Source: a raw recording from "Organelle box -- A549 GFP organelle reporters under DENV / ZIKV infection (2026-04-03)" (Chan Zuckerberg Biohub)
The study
Live A549 human lung adenocarcinoma cells, each well carrying one GFP-tagged organelle marker, were imaged in 3D every 6 h on a spinning-disk confocal, in two uninfected replicate wells, one Dengue-infected well and one Zika-infected well.

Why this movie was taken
It is one uninfected control field (well B6) of the MAP1LC3B set, for comparison with infected fields; nobody chose it for what it shows. Left: GFP-tagged MAP1LC3B, a marker for autophagosomes, as a maximum projection that may not span the cells' whole depth, shown with gamma 0.7; the brightest parts can saturate. Right: label-free phase of the same field, one plane. Nuclei and membranes have no channel of their own here, and none reports infection. Scale 0.352 µm per pixel. Only 4 frames, at 0, 6, 12 and 18 h after the first; in infected wells filming began a few hours after virus was added. Cells can move, divide or detach unseen between frames. Contrast is fixed across the set; bleaching, drift and focus are uncorrected. Fields of one well may overlap.

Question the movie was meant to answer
Without virus, how do the MAP1LC3B signal and the cells' shape, number and position compare across 18 h, and does anything change?

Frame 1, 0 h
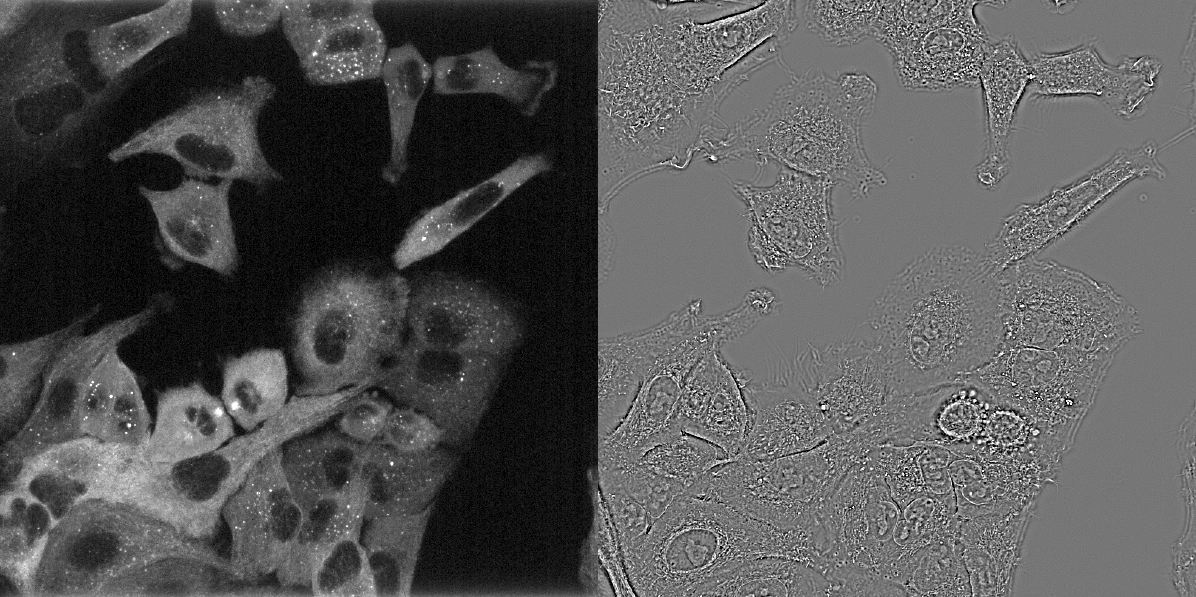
These A549 lung carcinoma cells carry GFP-tagged MAP1LC3B (LC3B), a ubiquitin-like protein that is mostly soluble in the cytosol until autophagy machinery attaches it to phosphatidylethanolamine on a growing autophagosome. Diffuse signal therefore mainly reports the free pool, and puncta probably report autophagosomes, which later fuse with lysosomes. Puncta number reflects formation minus clearance, so it cannot give flux by itself. Flaviviruses such as dengue and Zika are known to alter autophagy [PMC6321027]; this uninfected field shows how much the cells vary without them.

At the start, basal autophagy appears modest and uneven. Most cells have diffuse LC3B around darker nuclei with a scatter of small puncta, while a few, such as one at the edge of the sheet, hold a cluster of larger ones. Overall brightness also differs between neighbours, probably through reporter level or cell thickness.

The cells form a packed sheet beside open substrate, where spread and elongated cells extend protrusions. Two bright neighbours with small, lobed nuclei carry matching LC3B-rich spots about 6 µm apart, on either side of their shared border; they are probably newly divided sisters, the spots perhaps flanking the division bridge. Two small, rounded, blebbed cells lie side by side on or in the sheet. Both keep LC3B puncta and a dark, nucleus-like area, so they are probably not in mitosis; they could be sisters re-spreading after division, dying or poorly attached.

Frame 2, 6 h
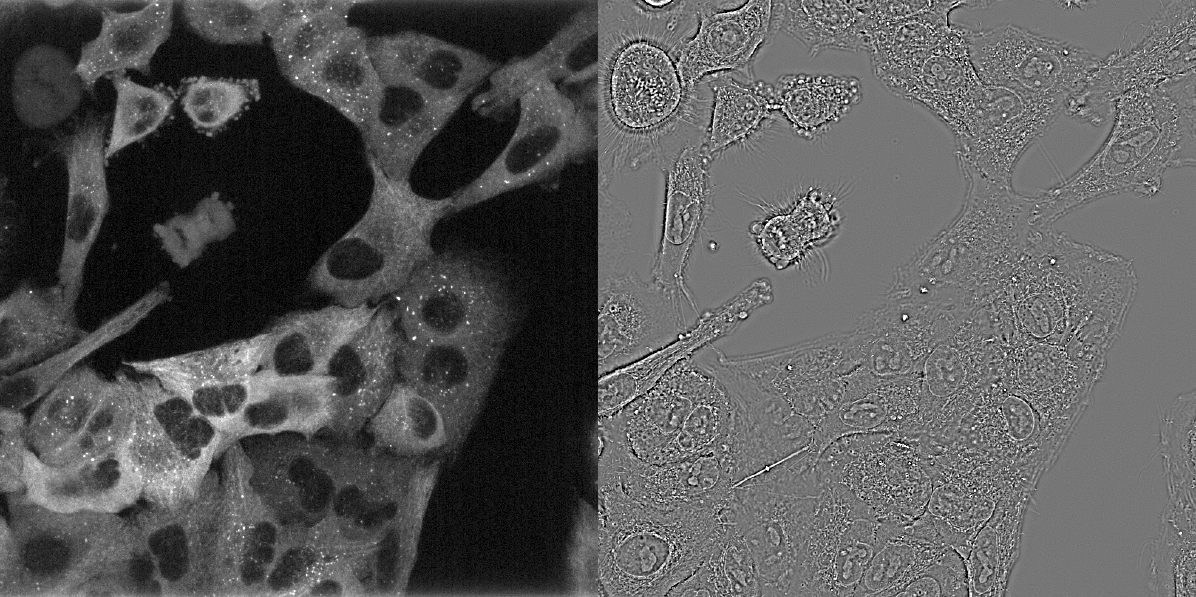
Without virus, these A549 cells keep dividing and moving while LC3B stays mostly diffuse. An isolated cell is completing division: its waist is pinching in, and two parallel dark bars, probably separated chromosome sets, exclude LC3B. Thin retraction fibres still tie it to the substrate. Its LC3B is about as bright as in a typical cell of the field but evenly spread, with no bright puncta where an average area that size would hold about five. This fits the repression of autophagosome formation reported in mitosis, although LC3 puncta are considered a poor readout of it [PMC7138195] and rounding could also move puncta outside the projected depth. A large, round cell nearby is probably mitotic too; it is also puncta-free, but really is dim. Two small blebbed neighbours joined by a beaded bridge may be sisters re-spreading.

Spread cells now bridge the upper group and the sheet, narrowing the open space, and cells facing the sheet across the outer channel have edged several micrometres toward it, but 6 h is too long to trace most individuals. The paired LC3B-rich spots are gone, consistent with a transient division structure. The two rounded cells in the sheet are also gone as such; one may have flattened near the same place. Puncta remain patchy between cells, with no field-wide rise.

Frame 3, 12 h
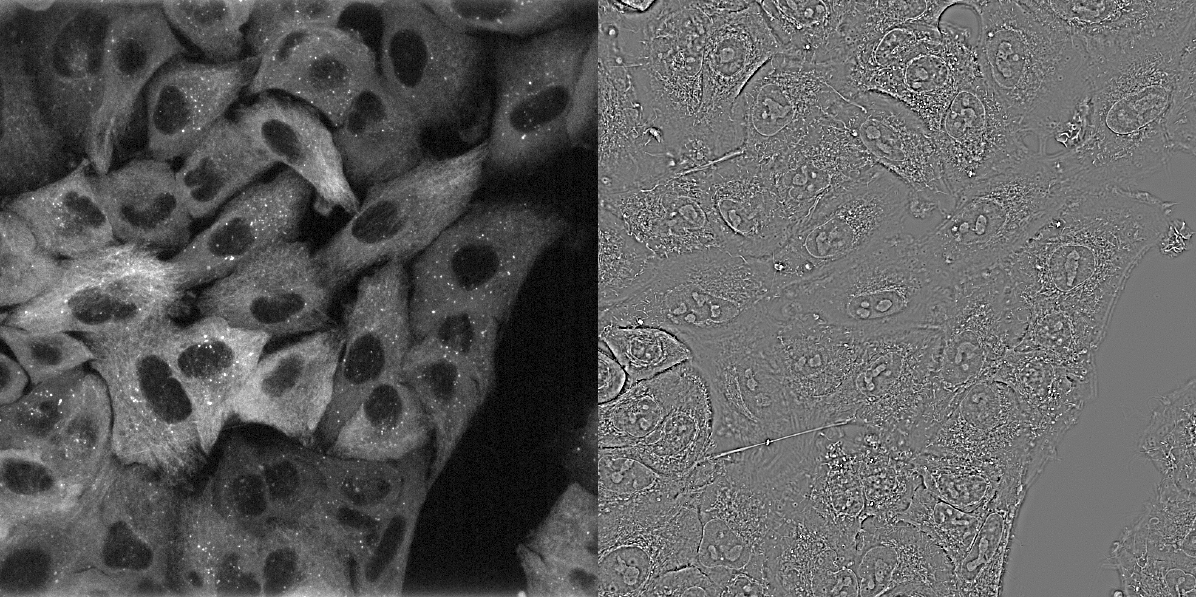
Without virus, these A549 cells have closed most of the gap between the upper group and the sheet, probably by combining migration and spreading with division. Broad, flattened cells with interphase-like nuclei now fill it, leaving only small holes. The sheet's outer free edge moved much less: its upper corner extended, while much of the edge below stayed in place or drew back by a few micrometres. Cells facing it across the outer channel did advance, by roughly 7–14 µm, so what narrowed that channel was mainly the opposing cells.

The dividing cell and the large round cell are no longer recognizable, and no clear mitotic figure remains. Two puncta-poor neighbours with indented nuclei lie near the division site and could be its daughters, but the 6 h gap prevents tracing them.

LC3B remains mainly cytosolic, with puncta clustered beside nuclei in some cells and sparse in others. Several bright cells show a fibrous pattern, most clearly in their spread margins and tapering ends, perhaps soluble LC3B along microtubules, with which LC3 is known to associate [PMC2843706], though folded or overlapping cytoplasm could look similar. Puncta per cell area are, if anything, slightly fewer than at 6 h, so nothing indicates a field-wide autophagy response to crowding.

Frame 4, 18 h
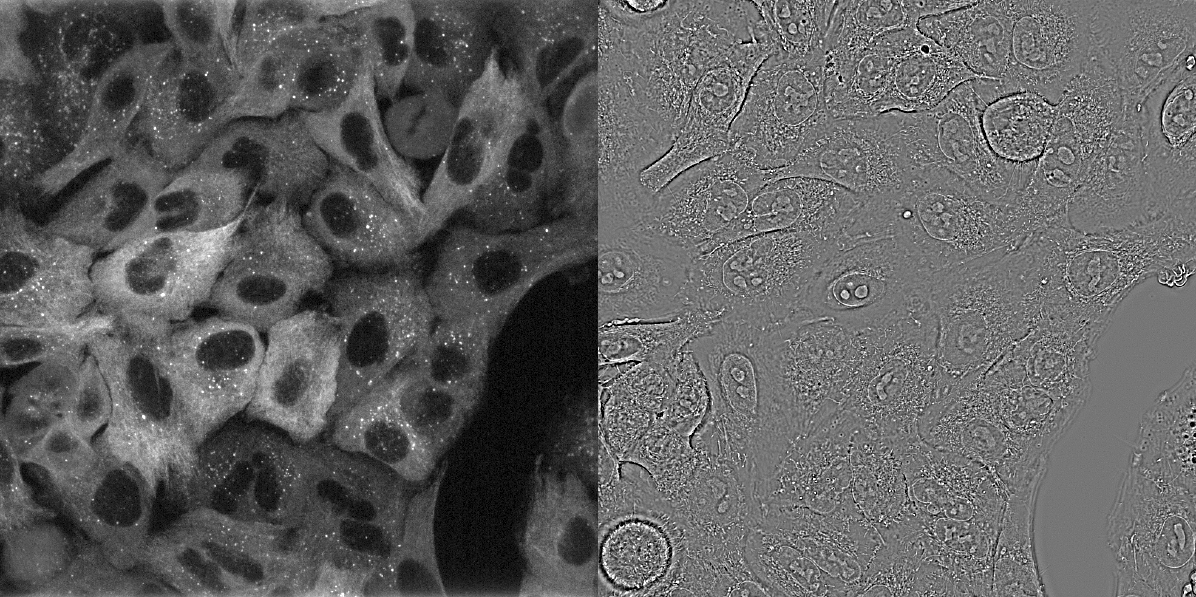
These uninfected A549 cells are still dividing and spreading as the sheet grows denser. A cell in the upper sheet has rounded up, with rather dim, nearly puncta-free LC3B and a faint central bar excluding it, probably a metaphase plate. Two other rounded cells, at the lower corner and far edge, may also be mitotic, and both lack bright puncta, but neither shows clear chromosomes. Mitosis had therefore not stopped at 12 h.

Open substrate shrinks from several sides. Cells close over the upper end of the channel, the lower part of the sheet's free edge advances by about 7–12 µm, probably by lamellipodial spreading, and cells on the opposite side come closer along part of their front. The middle of the sheet's edge barely moves.

LC3B puncta stand out more in some cells than at 12 h, most clearly in dim ones. A dim cell with a ring-shaped nucleus in the upper group and a dim cell below the bright central group both show several times more distinct puncta. This could mean more autophagosome formation or slower clearance, but the signal is also slightly sharper, so a change of focus could contribute. In the bright central group, one cell probably keeps its juxtanuclear puncta, now mostly on one side of the nucleus, while its neighbour stays diffuse. Fibrous LC3B persists in bright cells. The increase is patchy rather than uniform, and crowding cannot be named as its cause.

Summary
In these uninfected A549 cells, LC3B appears mainly as a diffuse cytosolic pool. Puncta probably mark autophagosomes, whose number reflects formation minus clearance. Basal autophagy looked modest and uneven throughout: neighbours differed in both puncta and diffuse brightness.

At 0 h, a packed sheet faced open substrate with scattered spread cells, and two bright neighbours shared LC3B-rich spots at their border, probably as newly divided sisters. By 6 h the spots were gone. One cell was cleaving in two, with even, puncta-poor LC3B of ordinary brightness, and spread cells bridged the upper group and the sheet. By 12 h flattened cells filled most of that gap, probably through migration, spreading and division together. At 18 h a rounded cell with a probable metaphase plate showed that division continued. The remaining channel narrowed from roughly 50 to 22 µm in its lower part: cells across it advanced in each interval, while the sheet's own edge moved little until its lower part advanced after 12 h and cells closed over the upper end. Diffuse LC3B stayed steady, while puncta became more distinct in some dim cells at 18 h.

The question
The movie answers this partly. Without virus, cell number in the field rises, from about 30 nuclei at 0 h to about 45 at 18 h by rough count, and open space shrinks as cell cover grows from a little over half to about nine tenths of the field. Shape shifts from isolated, elongated or angular cells to broader, packed ones, with probable mitotic rounding at 6 and 18 h. Positions change so much that few cells can be followed, although some along the outer edge and in the bright group probably persist. Mean LC3B brightness over cells is almost unchanged. Bright puncta stay at roughly 7–9 per 1000 µm² of cell area, lowest at 12 h, with no steady trend. Counted relative to local brightness they rise from about 3 at 12 h to 5 at 18 h, largely in dim cells; another uninfected field of the same well also rose then. Focus may contribute. So control cells vary in puncta without virus. One field, 6 h gaps, limited depth and uncorrected focus cannot exclude small changes, measure flux or separate division from immigration.

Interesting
1. Clearly or probably mitotic cells (6 and 18 h) have evenly spread, nearly puncta-free LC3B; some are dim, but the cleaving cell is not, so low reporter expression alone does not explain it. Autophagosome formation is repressed in mitosis in other cells, though LC3 puncta are a poor readout of this [PMC7138195]; rounding beyond the projected depth could also explain it. I am confident of the appearance, unsure of the cause. Full-depth stacks every few minutes with a chromatin marker and early markers such as WIPI2 or ATG13 would test it.

2. Interphase nuclei are consistently darker than cytoplasm, often about a quarter to a third as bright. In COS-7 and HeLa cells soluble EGFP-LC3 is instead enriched in the nucleus, and blocking nuclear export did not change this [PMC2843706]. Nuclear LC3B may be low here, or this tag or line may limit entry. I am fairly sure of the contrast, not its meaning. Endogenous LC3 staining and untagged GFP in the same cells would help.

3. Some cells have lobed, clustered or C-shaped nuclei (especially 6 and 18 h). These could reflect faulty division, line-specific instability, imaging stress or overlapping cells. My confidence is moderate for the shapes, low for the cause. Chromatin and lamin labels, frequent imaging and unimaged controls could distinguish these.

